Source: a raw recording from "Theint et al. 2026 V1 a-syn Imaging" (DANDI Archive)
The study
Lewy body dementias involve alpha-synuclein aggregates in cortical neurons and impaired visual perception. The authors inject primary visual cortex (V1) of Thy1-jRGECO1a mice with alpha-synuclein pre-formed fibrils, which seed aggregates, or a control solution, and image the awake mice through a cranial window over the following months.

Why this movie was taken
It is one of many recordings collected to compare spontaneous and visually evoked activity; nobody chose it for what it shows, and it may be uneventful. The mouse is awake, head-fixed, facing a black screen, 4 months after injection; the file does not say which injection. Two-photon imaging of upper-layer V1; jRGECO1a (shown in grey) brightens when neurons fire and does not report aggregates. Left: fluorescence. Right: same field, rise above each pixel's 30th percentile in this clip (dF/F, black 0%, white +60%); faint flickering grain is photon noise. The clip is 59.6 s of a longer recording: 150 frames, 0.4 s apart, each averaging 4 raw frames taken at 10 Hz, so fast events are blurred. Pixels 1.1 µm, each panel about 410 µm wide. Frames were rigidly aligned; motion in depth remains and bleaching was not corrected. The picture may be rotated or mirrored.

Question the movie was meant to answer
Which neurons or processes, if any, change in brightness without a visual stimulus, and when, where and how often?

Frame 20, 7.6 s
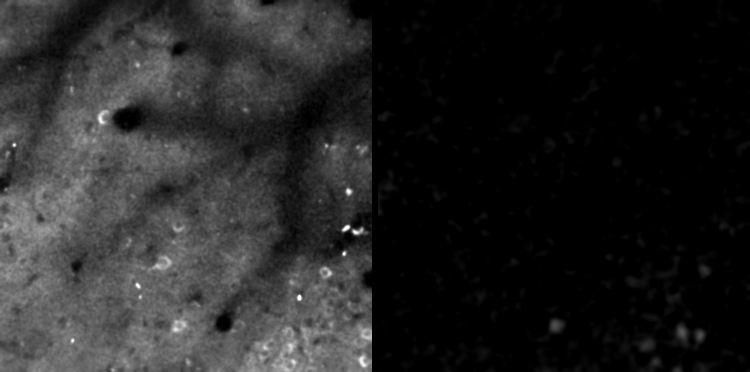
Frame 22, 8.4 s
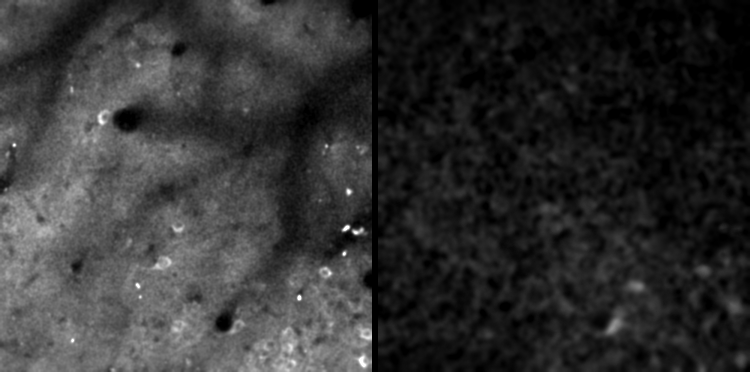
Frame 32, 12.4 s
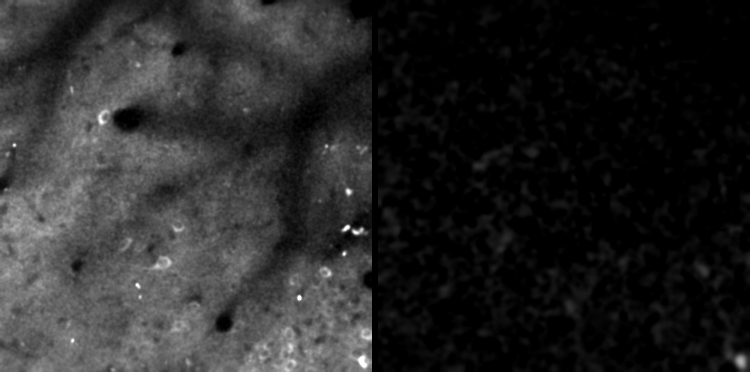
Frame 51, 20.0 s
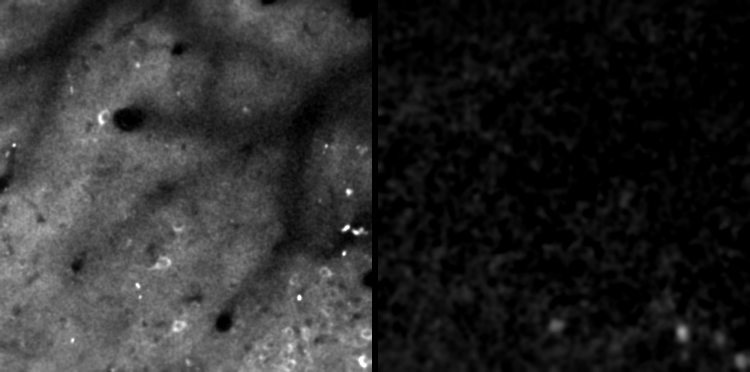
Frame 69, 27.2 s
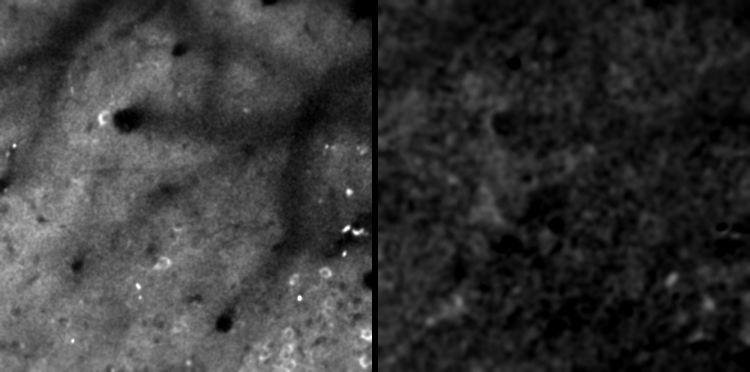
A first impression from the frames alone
The process-bearing neuron tends to fire during or shortly after diffuse rises and tissue shifts. Seen: nearly every bout falls within about 2 s of a field-wide event. It fires at 3.2 s near the end of the 2.0-3.6 s rise, at 29.2 s after the 26.8-27.2 s depth shift, at 36.4 s within the 36.0-36.8 s rise, at 45.2 s after the 43.6-44.4 s plane jumps, and at 56.8 s after the 56.4 s rise. The 33.2 s burst is the exception. Dendrites light with the soma in the strong bouts, so those are not focus changes. Established: movement and arousal change V1 firing and also displace the brain. Inference: this may be a movement- or arousal-related cell. Diffuse rises are frequent, so chance overlap is a real alternative.

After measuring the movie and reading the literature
One neuron's bouts: no proven link to flickers
One visual-cortex neuron really does fire in seven bouts in a minute without a stimulus, but field-wide brightness rises and tissue shifts are so frequent that this clip cannot show whether the bouts are linked to them or only overlap by chance.

The decisive tests cannot be run: no running or pupil record accompanies this file and the full recording is unavailable. The clip is also weak evidence either way. A simulated cell perfectly locked to the events would be detected in only 27%, 67% or 0% of runs, depending on the event set.

What is seen is one neuron with visible dendrites firing in seven bouts, starting at 3.2, 16.4, 29.2, 33.2, 36.4, 45.2 and 56.8 s, 14-54% above baseline after surround subtraction. The left dendrite brightens with the soma in the three strongest. The first reader missed 16.4 s. The tissue also moves, at 26.8-28.4 and 43.6-44.8 s. In the first shift three nearby somata fall to 6-14% below baseline while this neuron stays within 2%. Its bouts are therefore not focus changes.

The link to field-wide events is not shown. Sixteen neuropil peaks occur in a minute; windows reaching 2 s after them cover 65% of the clip, tissue shifts raise this to 76%, and symmetric 2 s windows cover 89%. Six of seven bouts near neuropil peaks gives p=0.22, four of seven near shifts 0.21-0.25, seven of seven near either 0.10-0.13. Only 7 of 16 neuropil peaks and 4 of 7 shift groups are followed by a bout. Across a grid of thresholds, 0 of 44 tests reached p<=0.05 for each of three windows.

Several measurements lean the other way. Nine of 44 tests with a ±0.8 s window reached p<=0.05, uncorrected and mutually correlated. Mean signal is higher in the displaced epoch (13.4% versus 2.9%, p=0.053), but that is one epoch chosen afterwards. Raw correlation with neuropil is 0.25, p<0.01, falling to 0.17, p=0.14, without slow trends. The first reader's own spans give 5/7, p=0.013, but were picked with the bouts in view.

Compared with its neighbours the cell is ordinary: 17th of 42 regions in neuropil correlation, 0.16 against a median of 0.14; four other spontaneous movies give medians of 0.13-0.16. Across six movies, onsets slightly exceed cover in five, so weak general coupling is plausible.

I favour chance overlap plus this weak coupling at 65%, and leave 30% for a movement- or arousal-linked cell. The latter would be ordinary: 28% of excitatory V1 neurons respond to locomotion in darkness (PMC5030095). The source paper could not be opened. Nothing new is claimed.

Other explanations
1) Movement- or arousal-linked cell, about 30%. For: its longest activity (29.2-34 s, a small rise at 28.4 s) begins during or just after the 26.8-28.4 s displacement; 45.2 s follows the 43.6-44.8 s jumps; the epoch and ±0.8 s results above. Against: 3.2, 16.4 and 56.8 s have no shift event (4 of 7 do); 3 of 7 shift groups have no bout; no behaviour measured; correlation with neuropil peaks at -0.4 to 0 s, not at a delay. Cells d (r=0.38; 3/3 onsets near shifts) and j (r=0.33) look more coupled, though depth change may contribute. 2) Depth-motion artefact, about 2%: the cell stays flat in shifts when neighbours change, and dendrites fill. 3) Neuropil contamination or illumination gain, about 3%: bouts of +14 to +54% exceed neuropil swings of under 14 points. The bright-spot control was inconclusive: partly saturated spots also correlate with neuropil, r 0 to 0.52, and dark vessel with slope 1.01, so part of the field-wide rises may be optical.

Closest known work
Nearest, opened: PMC5030095 (passages). Same: awake mouse V1, two-photon calcium imaging, no visual stimulus. Differs: running measured, GCaMP6f, populations; 28% of excitatory neurons locomotion-responsive in darkness versus 47% with stimuli. Nothing is left as new here: a movement link, if real, would be one more such cell. PMC7318612 (opened, passages): axial shifts in awake mouse V1 change signals and apparent correlation with running, mainly in small structures; it studies boutons. PMC6450901 (opened, abstract and introduction passages): variable population and body coupling; rat motor cortex. Abstract only: PMC5519560, stimulus-independent neuropil fluctuations coherent across mouse V1; PMC13171287, population coupling in macaque V1/V4.

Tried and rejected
Depth artefact: rejected. Peri-event tests with several windows and thresholds: no link in 'after' windows, suggestive ±0.8 s results. Lag analysis: no delayed peak. Power simulation: clip inadequate. Illumination control: inconclusive. Not possible: full recording, running or pupil comparison, source paper. Corrected since the first version: 14.8 s was wrongly listed as a rise without a bout, and 41.2 and 47.6 s are followed by small rises under the sensitive threshold; the movement rival was raised from 20 to 30%. Preparation of the movie: averaging 4 raw frames limits timing to about 0.4 s, so order within a window is uncertain; whole-pixel rigid alignment leaves sub-pixel residuals and hides the size of the original shift; the excerpt is 600 of 3000 raw frames. Averaging and alignment could not create bouts with filled dendrites, but a short excerpt could create or hide the apparent link.

